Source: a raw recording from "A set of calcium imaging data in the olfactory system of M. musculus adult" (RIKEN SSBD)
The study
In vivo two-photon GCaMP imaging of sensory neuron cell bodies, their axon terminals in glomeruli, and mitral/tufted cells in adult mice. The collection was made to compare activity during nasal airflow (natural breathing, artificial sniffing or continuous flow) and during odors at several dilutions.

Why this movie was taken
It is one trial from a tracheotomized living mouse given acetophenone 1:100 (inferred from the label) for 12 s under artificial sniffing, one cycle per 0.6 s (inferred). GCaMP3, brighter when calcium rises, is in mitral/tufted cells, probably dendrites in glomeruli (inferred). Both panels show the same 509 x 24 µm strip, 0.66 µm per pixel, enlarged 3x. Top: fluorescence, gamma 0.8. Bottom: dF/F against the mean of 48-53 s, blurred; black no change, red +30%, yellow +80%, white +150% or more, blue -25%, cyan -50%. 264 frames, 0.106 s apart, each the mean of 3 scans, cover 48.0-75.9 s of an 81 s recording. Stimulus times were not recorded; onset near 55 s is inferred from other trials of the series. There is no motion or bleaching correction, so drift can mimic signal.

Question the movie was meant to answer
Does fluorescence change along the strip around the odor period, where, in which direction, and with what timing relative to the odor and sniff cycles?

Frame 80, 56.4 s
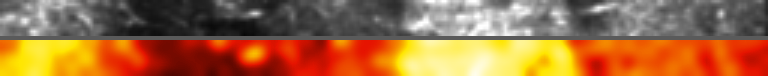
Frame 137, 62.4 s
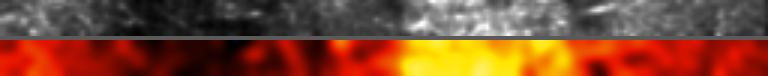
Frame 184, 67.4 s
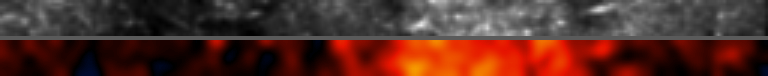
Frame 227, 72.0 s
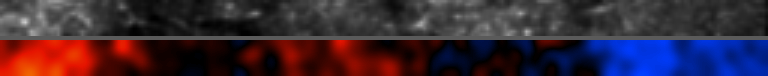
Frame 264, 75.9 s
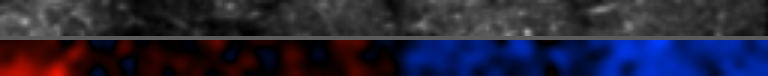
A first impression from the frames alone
Far-end tufts switch from excitation to a pulseless state below baseline when odor ends. Seen: these tufts were still above their mean in the 67.4 s trough, below it by 67.8 s, and 16-21% below afterwards, with almost no sniff pulse until a partial return by 75 s. Neighbours kept pulsing, so airflow continued. A level below the airflow-inclusive baseline together with loss of the pulse suggests that tonic and airflow-driven calcium were both removed. Inference: adapted sensory neurons, inhibition of their terminals, inhibition of the tufts, or an intrinsic afterhyperpolarization. A slip of about 6% before odor means part of the offset may be drift, and blood-volume absorption could add a slow fall, but neither easily abolishes the pulse alone.

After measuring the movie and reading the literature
After odor, some glomeruli go dark and nearly pulseless
In four of four trials from one field in one mouse, when a 12 s odor ended, one odor-excited part of the olfactory bulb fell below its pre-odor level and for about 2 s lost most of its sniff rhythm, while two neighbouring glomeruli pulsed more strongly than before; why is untested.

No blank trial, calcium-independent channel or recording of sensory terminals was available, so the cause is untested. What is seen comes from one field in one animal, four trials of one odor.

Air is drawn through the nose about every 0.6 s, and mitral/tufted dendrites in several glomeruli pulse with it before odor. When odor ended, the far-end tufts fell to 19-24% below baseline in 4 of 4 trials, deeper than their own baseline troughs. Their air-locked pulse fell to 7, 17, 21 and 21% of baseline for the first 2 s; only the main trial reached noise. The first reader's pulseless state is thus nearly right for about 2 s, not for the whole period. By the end of the excerpt the pulse had recovered a larger fraction than the level in 4 of 4.

Airflow continued: the left and middle glomeruli pulsed more than before odor in 4 of 4. The effect is graded, since the central glomerulus lost about half its pulse in 3 of 4.

Processing could alter sizes but hardly produce this. Averaging three scans acts equally at all times. The baseline is fixed at 48-53 s; in trial 9 the far end had already slipped and its pulse had shrunk before odor, which exaggerates that trial but not the others. The excerpt stops at 75.9 s, so full recovery is inferred from similar baselines across trials. The display black level inflates gray values, so decoded dF/F is quoted. Bright structures that should have served as stable references fell too, so focus change is excluded only by specificity and repetition.

I favour adaptation or silencing of sensory input, at about 40%. Within the far end the drop follows the pre-odor pulse after brightness is removed, and not the odor response. That second result, and the strongly driven but less affected central glomerulus, also count against simple adaptation. Inhibition from active neighbours fits nearly as well. Lingering odor at a suppressive dose is possible, since the middle glomerulus keeps an odor-phase pulse, though no dip appears as odor arrives. A nonlinear indicator may shrink the pulse; one trial allowed a test and opposed it. I withdraw the claim that the pulse returns at its old phase, because it fails against the left glomerulus.

The nearest paper opened, PMC13066794, already reports suppression of odor-excited mitral/tufted glomeruli after odor. Only the loss and early return of the airflow pulse was not found in print, and the unread probable source may plot it.

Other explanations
1. Circuit inhibition of tufts or terminals, or M/T threshold adaptation: about 33%. FOR: left and middle glomeruli stay active after odor in 4 of 4; PMC13066794 leans this way. AGAINST: nothing measured excludes it.
2. Lingering odor at a dose that suppresses the far end: about 15%. FOR: the middle glomerulus keeps an enlarged pulse that has left its pre-odor phase for the odor phase, 4 of 4, against either reference; PMC11908152 reports decreasing-then-increasing dose responses. AGAINST: no dip as odor arrives, 0 of 4, though the rise is too fast to settle it.
3. Intrinsic afterhyperpolarization: about 6%.
4. Indicator nonlinearity: a low standing calcium could shrink the pulse that GCaMP3 shows. It may contribute to the pulse loss, not to the fall in level. AGAINST: at equal level in trial 9 the pulse was 0.004-0.010 early and 0.048 late. The other three trials gave no level-matched windows, so this is 1 of 1 testable.
5. Drift, defocus, bleaching, blood volume: about 6%. FOR: trial 9 slips before odor; baseline brightness falls 6% from trial 6 to trial 10 (0.243 to 0.228); image correlation in the far end drops to 0.72-0.82 after odor; the bright process and spot, tried as stable references, fall too (-24 to -43%). AGAINST: 4 of 4 repetition, neighbours rising, gap falling only 4-10%, partial recovery.

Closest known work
NEAREST: PMC13066794 (opened, passages): two-photon imaging of M/T dendrites in mouse glomeruli, acetophenone among the odors. Same: glomeruli excited during odor are suppressed after it, others become active, for seconds; mechanism open. Differs: GCaMP6f and no artificial sniffing in a tracheotomized mouse; the passages read do not treat loss of an airflow pulse. LEFT AS NEW: only the pulse loss and its return ahead of the level.
PMC8059884 (opened): M/T suppression often with reduced glutamate, adaptation one named cause; not post-odor airflow pulses.
PMC11908152 (opened): decreasing-then-increasing M/T dose responses, acetophenone included; during odor.
PMC13116878 (opened): basal glomerular activity partly airflow-driven, falls with a plugged nostril.
PMC6597857 (opened): artificial inhalation, clean-air responses, suppression in MTCs; no post-odor pulse loss in passages read.
PMC3578271 (opened): OFF and INHIBITED juxtaglomerular cells; inhibition during odor, rapid recovery.
PMC4585128 (opened, undershoot terms not found; abstract read): habituation after 30 s odor attributed to peripheral input.
Patterson 2013 (odor afterimage): seen only as a citation.

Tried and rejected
Phase-preserved return of the pulse: withdrawn, it depends on the reference glomerulus. Bright process and spot as stable references: rejected, both fall. Gray-panel dF/F as headline size: rejected, black level inflates it. Block-wise drop against brightness: a confound (rho 0.84-0.87), so partial correlations are given. Indicator nonlinearity: opposed in the only trial with level-matched windows. Dip at odor arrival: not found, 0 of 4. Depth set by preceding odor excitation: not supported across or within glomeruli. Airflow stop: rejected, left and middle glomeruli pulse in 4 of 4. Motion: at most 0.4 display pixel in the far end. Repeated frames: none.

